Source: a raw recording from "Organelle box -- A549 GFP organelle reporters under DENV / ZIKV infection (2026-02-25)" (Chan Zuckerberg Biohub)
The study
Live A549 human lung adenocarcinoma cells, each well carrying one GFP-tagged organelle marker, were imaged in 3D on a spinning-disk confocal in two uninfected control wells, a Dengue-virus well and a Zika-virus well. The collection lets organelles and cell shape be compared across these conditions.

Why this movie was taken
It is one of nine Zika fields (well D1) with this marker; nobody chose it for what it shows, and it may be uneventful. Left panel: GFP-tagged EDC4, a marker for P-bodies, as a maximum projection that may not span the whole cell depth (gamma 0.7, fixed contrast; the brightest parts can saturate). Right panel: label-free phase of the same field, one plane. 0.352 µm per pixel. Only 4 frames, at 0, 6, 12 and 18 h after the first frame; filming began a few hours after virus was added, exact delay and dose not given. No channel reports which cells are infected. Cells can move, divide or detach unseen between frames. Bleaching, drift and focus are uncorrected. Fields of one well may overlap and are not independent replicates.

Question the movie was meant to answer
In a Zika-exposed well, do the EDC4 signal, cell shape or cell number change over 18 h, and if so how and in which cells, compared with uninfected and Dengue wells?

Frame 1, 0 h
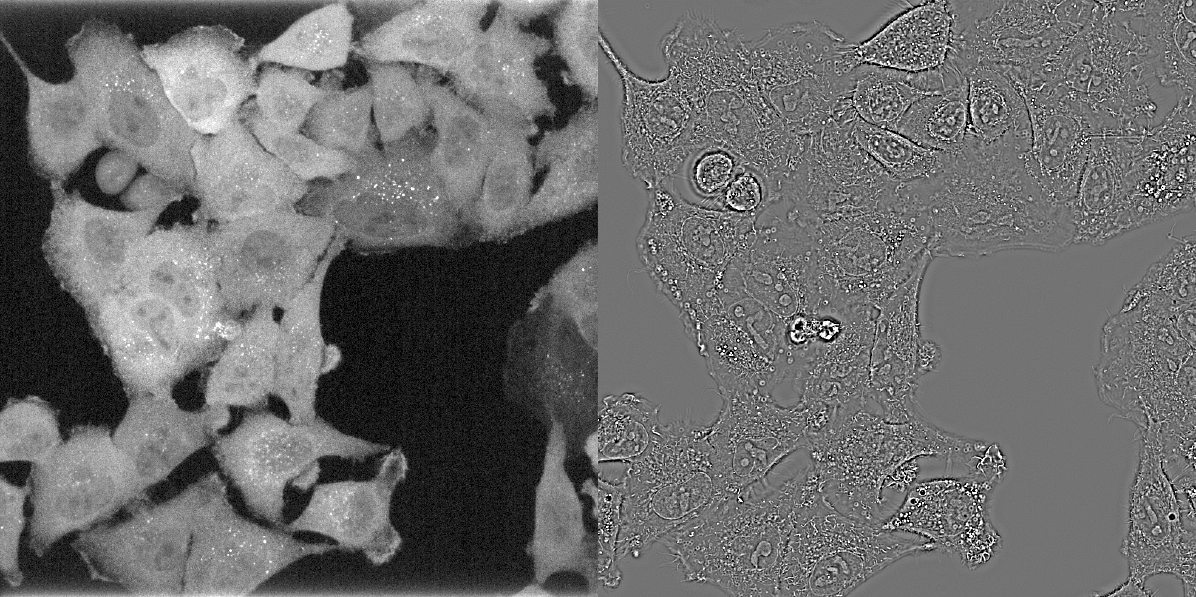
These A549 cells are epithelial cells carrying GFP-tagged EDC4, a scaffold that links the decapping enzyme DCP2 to its activator DCP1. EDC4 exchanges between a soluble pool and P-bodies, condensates of translationally repressed mRNA and decay factors. Zika virus replicates its RNA genome on ER membranes in the cytoplasm. In other work, flavivirus RNA fragments stall the 5'-3' exonuclease XRN1, and West Nile and Dengue viruses draw P-body proteins such as DDX6, LSm1 and XRN1 to their replication sites (PMC6797609); whether EDC4 follows in Zika infection is open. The experiment asks whether EDC4 redistributes, or cells change shape or are lost, over 18 h.

A few hours after virus addition, most cells are spread and joined in islands bordering open substrate, with intact nuclei and nucleoli, so there is no widespread cytopathic damage. Much EDC4 is diffuse, and P-bodies appear as puncta, often near nuclei. Their number varies: one broad cell at an island edge has many bright puncta over a dim soluble pool, while several neighbours show few. Uninfected and Dengue fields hold a similar mixture at this time, so it probably reflects cell state, expression or captured depth rather than infection.

Two adjoining rounded cells with nearly smooth EDC4 signal may be recent daughters, since P-bodies disperse in mitosis in other work, but they could be detaching. A pair of small refractile bodies in the central island is probably the remains of a dead cell; a coarse EDC4 clump coincides with one of them.

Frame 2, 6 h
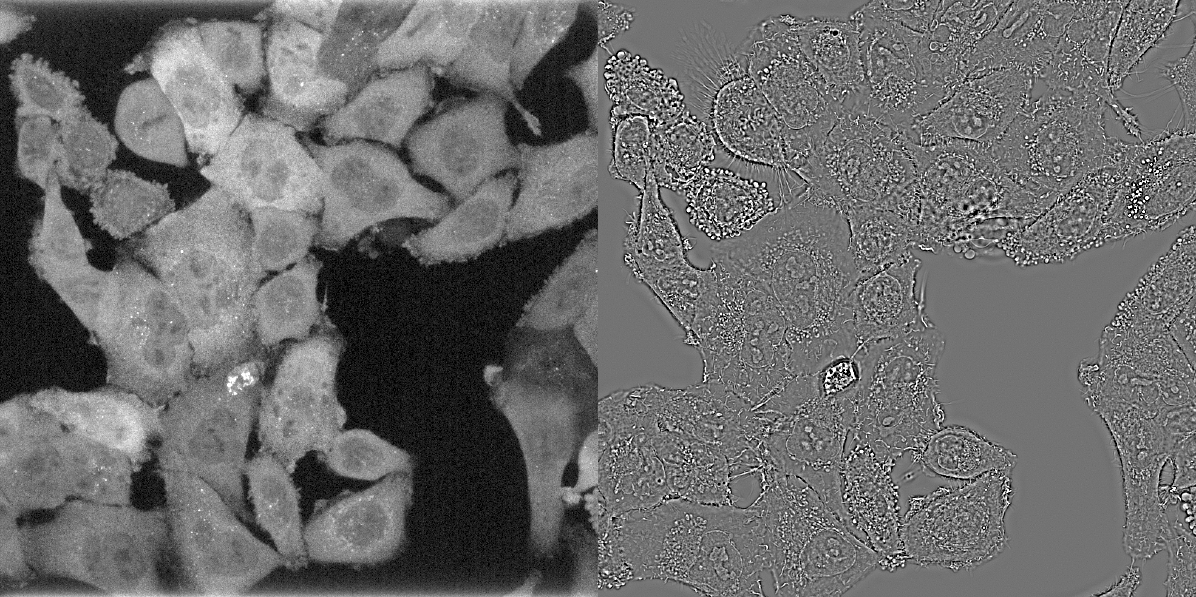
Fewer bright P-bodies stand out at 6 h, while diffuse cytoplasmic EDC4 persists: their density falls from about 81 to 49 per 10,000 µm² of cell area. This is unlikely to be a Zika effect, because two uninfected and two Dengue fields drop by a third to a half or more over the same 6 h. A response shared by every well, such as recovery from handling or a change of medium, or bleaching, fits better than viral RNA diverting P-body proteins. The central pair, probably the same cells as before, keeps a perinuclear cluster in one and scattered puncta in the other.

The islands have rearranged without obvious net cell loss. Several upper-left cells are now compact with beaded edges, suggesting blebbing or incomplete spreading. An uninfected field also contains a compact beaded cell, so this is not by itself damage by virus; recent division is one possible cause. Beside them, a rounded cell holds mostly smooth EDC4, with a few remaining puncta, crossed by a dark bar, and trails retraction fibres, so it is probably in mitosis with a metaphase plate. Cells are therefore still dividing. The punctate broad cell and the earlier doublet cannot be traced confidently.

A refractile body with coarse, intense EDC4 signal inside it now lies on or within a central cell, probably dead-cell debris, perhaps engulfed, rather than enlarged P-bodies.

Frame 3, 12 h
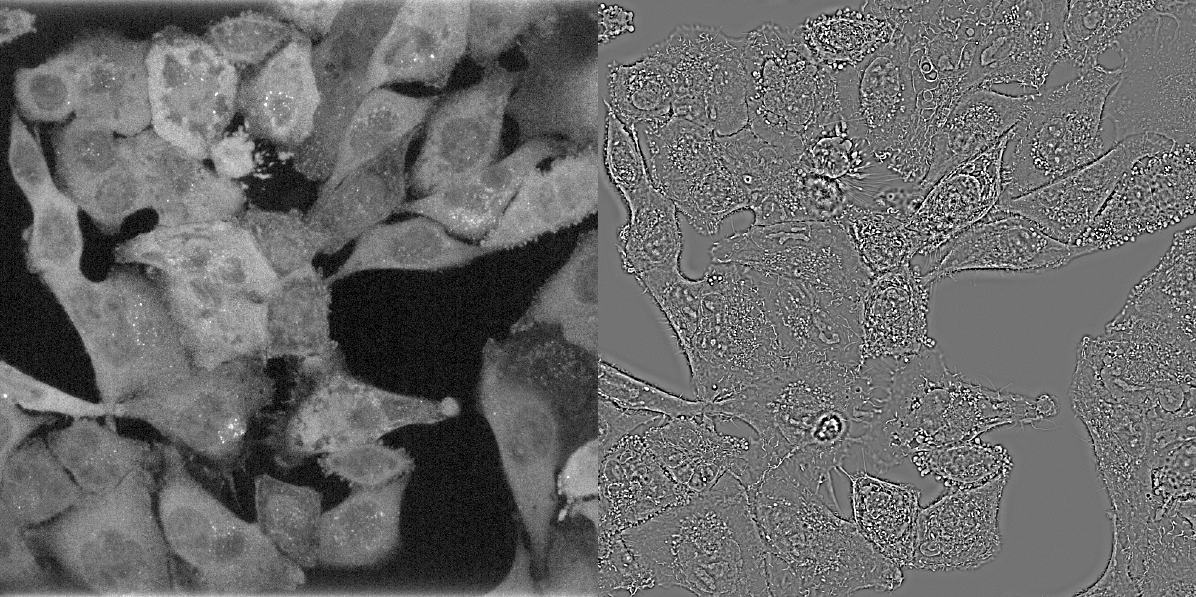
P-bodies persist at 12 h: their density across the field is unchanged since 6 h, at about 47 per 10,000 µm², and they are conspicuous in several upper cells. In two uninfected fields it falls by about half over this interval, so P-bodies are being kept or re-formed here while they go on declining there; with one Zika well this is a lead, not a demonstrated viral effect. The central-left cell, probably the same one as before, still carries a cluster beside its nucleus.

The refractile body, with its coarse signal, now sits close to the nucleus of a central cell. The body has shrunk from about 130 to 80 µm² and its EDC4 signal is dimmer, which favours an engulfed corpse being digested, though bleaching or a change of focus could contribute.

Beside the upper island, a rounded cell with intense, nearly smooth EDC4 is pressed against a second rounded body lying above focus, and long retraction fibres spread from them with scraps of EDC4-bearing cytoplasm. A dividing pair in an uninfected field looks much the same, so this may be a cell finishing mitosis; a dying or detaching cell is the alternative, as no separated chromosomes are clear.

Irregular dark areas that exclude EDC4 occupy the cytoplasm of one upper cell, around its nucleus, and of a cell bordering the central gap, suggesting vacuoles. Zika induces ER-derived vacuolation in other work (PMC6971992), but stress can too. Most cells remain spread and attached, and the beaded upper-left cells are no longer evident, so they may have spread again or moved.

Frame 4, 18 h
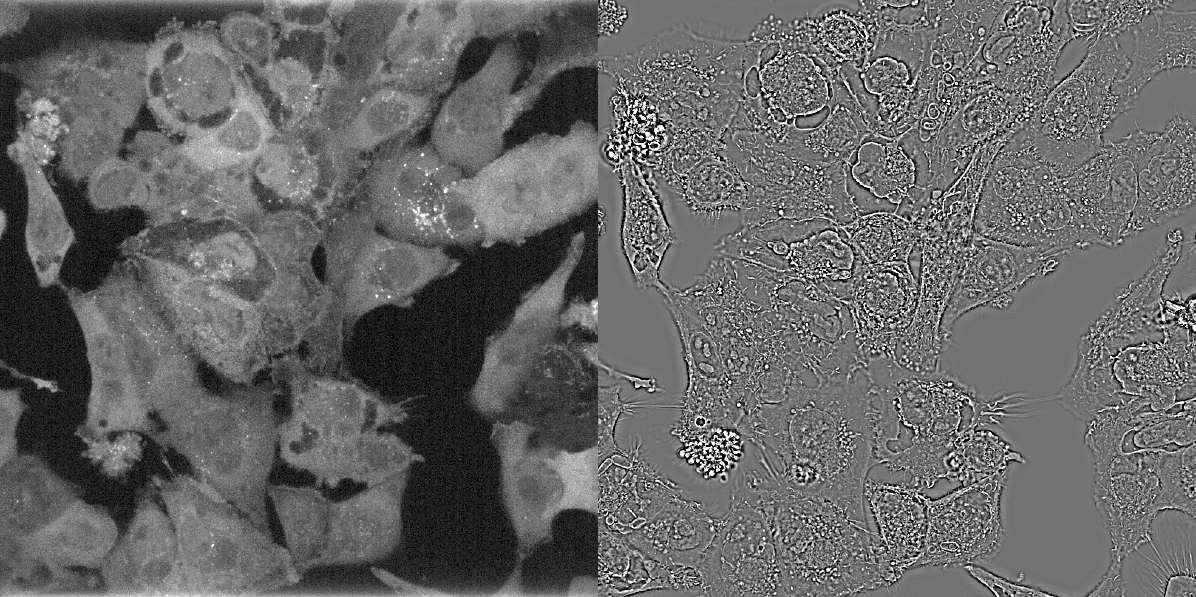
Vacuolation has spread and enlarged: by 18 h several upper-island cells have EDC4-poor crescents, outlined in phase, that wall off a central body from a thin outer rim. In several of these cells the body is more than a nucleus: it holds granular organelles or P-bodies, and the most regular is about 25 µm across, so the nucleus and surrounding cytoplasm have been drawn together. In the central island, one cell's EDC4 is likewise concentrated around the nucleus within a dim zone. The crescents and dim zone remain several-fold brighter than open substrate, consistent with fluid-filled space between thin layers of cytoplasm. The vacuoles beside the central gap persist and look larger. A second Zika field also shows large EDC4-poor spaces at 18 h; two uninfected fields show none as large, and one Dengue cell has a cluster of small round ones. Zika can swell ER into vacuoles that precede paraptosis-like death in other work (PMC6971992), so this fits infection, but stress could look similar. One cell enclosed by another remains possible, especially where a second nucleus lies in the bright outer cytoplasm.

Cell death has also become more evident. Knobbly clusters at the left edge, lower left and right edge are probably dying cells fragmenting into blebs, though most cells remain attached.

P-bodies have not collapsed; their density rises to about 71 per 10,000 µm², whereas uninfected fields have fallen to about 14 and 23. One upper-right cell carries many large, bright puncta, while neighbours are mostly diffuse. In the central cell, the refractile body has shrunk further, to about 55 µm², and has almost lost its EDC4 signal, as expected if a corpse is being digested.

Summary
EDC4 scaffolds mRNA decapping and exchanges between a soluble pool and P-bodies, condensates of repressed mRNA. Zika replicates on ER membranes in the same cytoplasm and, in other work, swells ER into vacuoles (PMC6971992); related flaviviruses divert P-body proteins (PMC6797609). At 0 h most A549 cells were spread in islands, with diffuse EDC4 and variable P-bodies. At 6 h bright P-bodies were fewer, as in every uninfected and Dengue field compared, several upper-left cells were compact and beaded, and one rounded cell was probably in mitosis. At 12 h P-body density had held, and EDC4-free spaces, probably vacuoles, had appeared in an upper cell and beside the central gap. By 18 h these spaces were larger and in more cells, some walling off the nucleus and nearby cytoplasm from a thin rim; P-bodies had partly recovered, and knobbly clusters suggested dying cells. Most cells remained attached throughout. The late sequence fits infection damaging the endomembrane system and killing some cells, but the cause was not observed.

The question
Partly. Cell shape changed most clearly: vacuole-like spaces appeared at 12 h and spread by 18 h, mainly in the upper and central islands. A second Zika field shows similar spaces at 18 h; two uninfected fields show none as large, and of two Dengue fields one has a cell with clustered small round vacuoles. P-body density went from about 81 to 49, 47 and 71 per 10,000 µm² of cell area. The first drop is common to all wells, but the later course differs: by 18 h uninfected fields had fallen to about 14 and 23 and Dengue fields to about 45 and 25, while the two Zika fields stood at about 71 and 95. Diffuse EDC4 signal fell by about a third in both Zika fields, but also in one Dengue field and by 13-21% in uninfected fields, so it is not distinctive. Cell number showed no obvious large decline, and the area covered by cells rose from about 76% to 87%; movement and division prevent a reliable count. With no infection marker, affected cells cannot be called infected. Two fields from one well per virus are not independent replicates, fields differ in cell density, and bleaching, captured depth and dead-cell debris weaken P-body counts.

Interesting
1. Vacuoles enclose the nucleus and its surrounding cytoplasm at 18 h, while nearby cells look normal. They could be swollen ER in cells at a later infection stage. I am fairly confident of EDC4-poor spaces, but unsure of their origin. ER and endolysosome markers, with staining for viral envelope protein or double-stranded RNA, would test this; cell-boundary imaging would rule out one cell enclosed by another.

2. P-bodies persist or recover late in both Zika fields while declining in uninfected and Dengue fields, and one upper-right cell holds many large ones beside mostly diffuse neighbours. Translation shut-off or stress could add repressed mRNA, but punctate cells also exist at 0 h and in a Dengue field. The difference in counts is clear; its cause is unknown. Replicate wells and full-depth imaging with DCP1A, G3BP1, cell-cycle and viral markers would separate these.

3. A refractile body on or within a central cell shrinks from about 130 µm² at 6 h to 80 at 12 h and 55 at 18 h while the EDC4 signal inside it fades, perhaps a corpse engulfed and digested by an epithelial neighbour. Confidence is moderate at best, as the intervals are 6 h and the body may not be the same one. Frequent 3D imaging with membrane and lysosome markers would test uptake; viral staining could ask whether corpses carry virus.

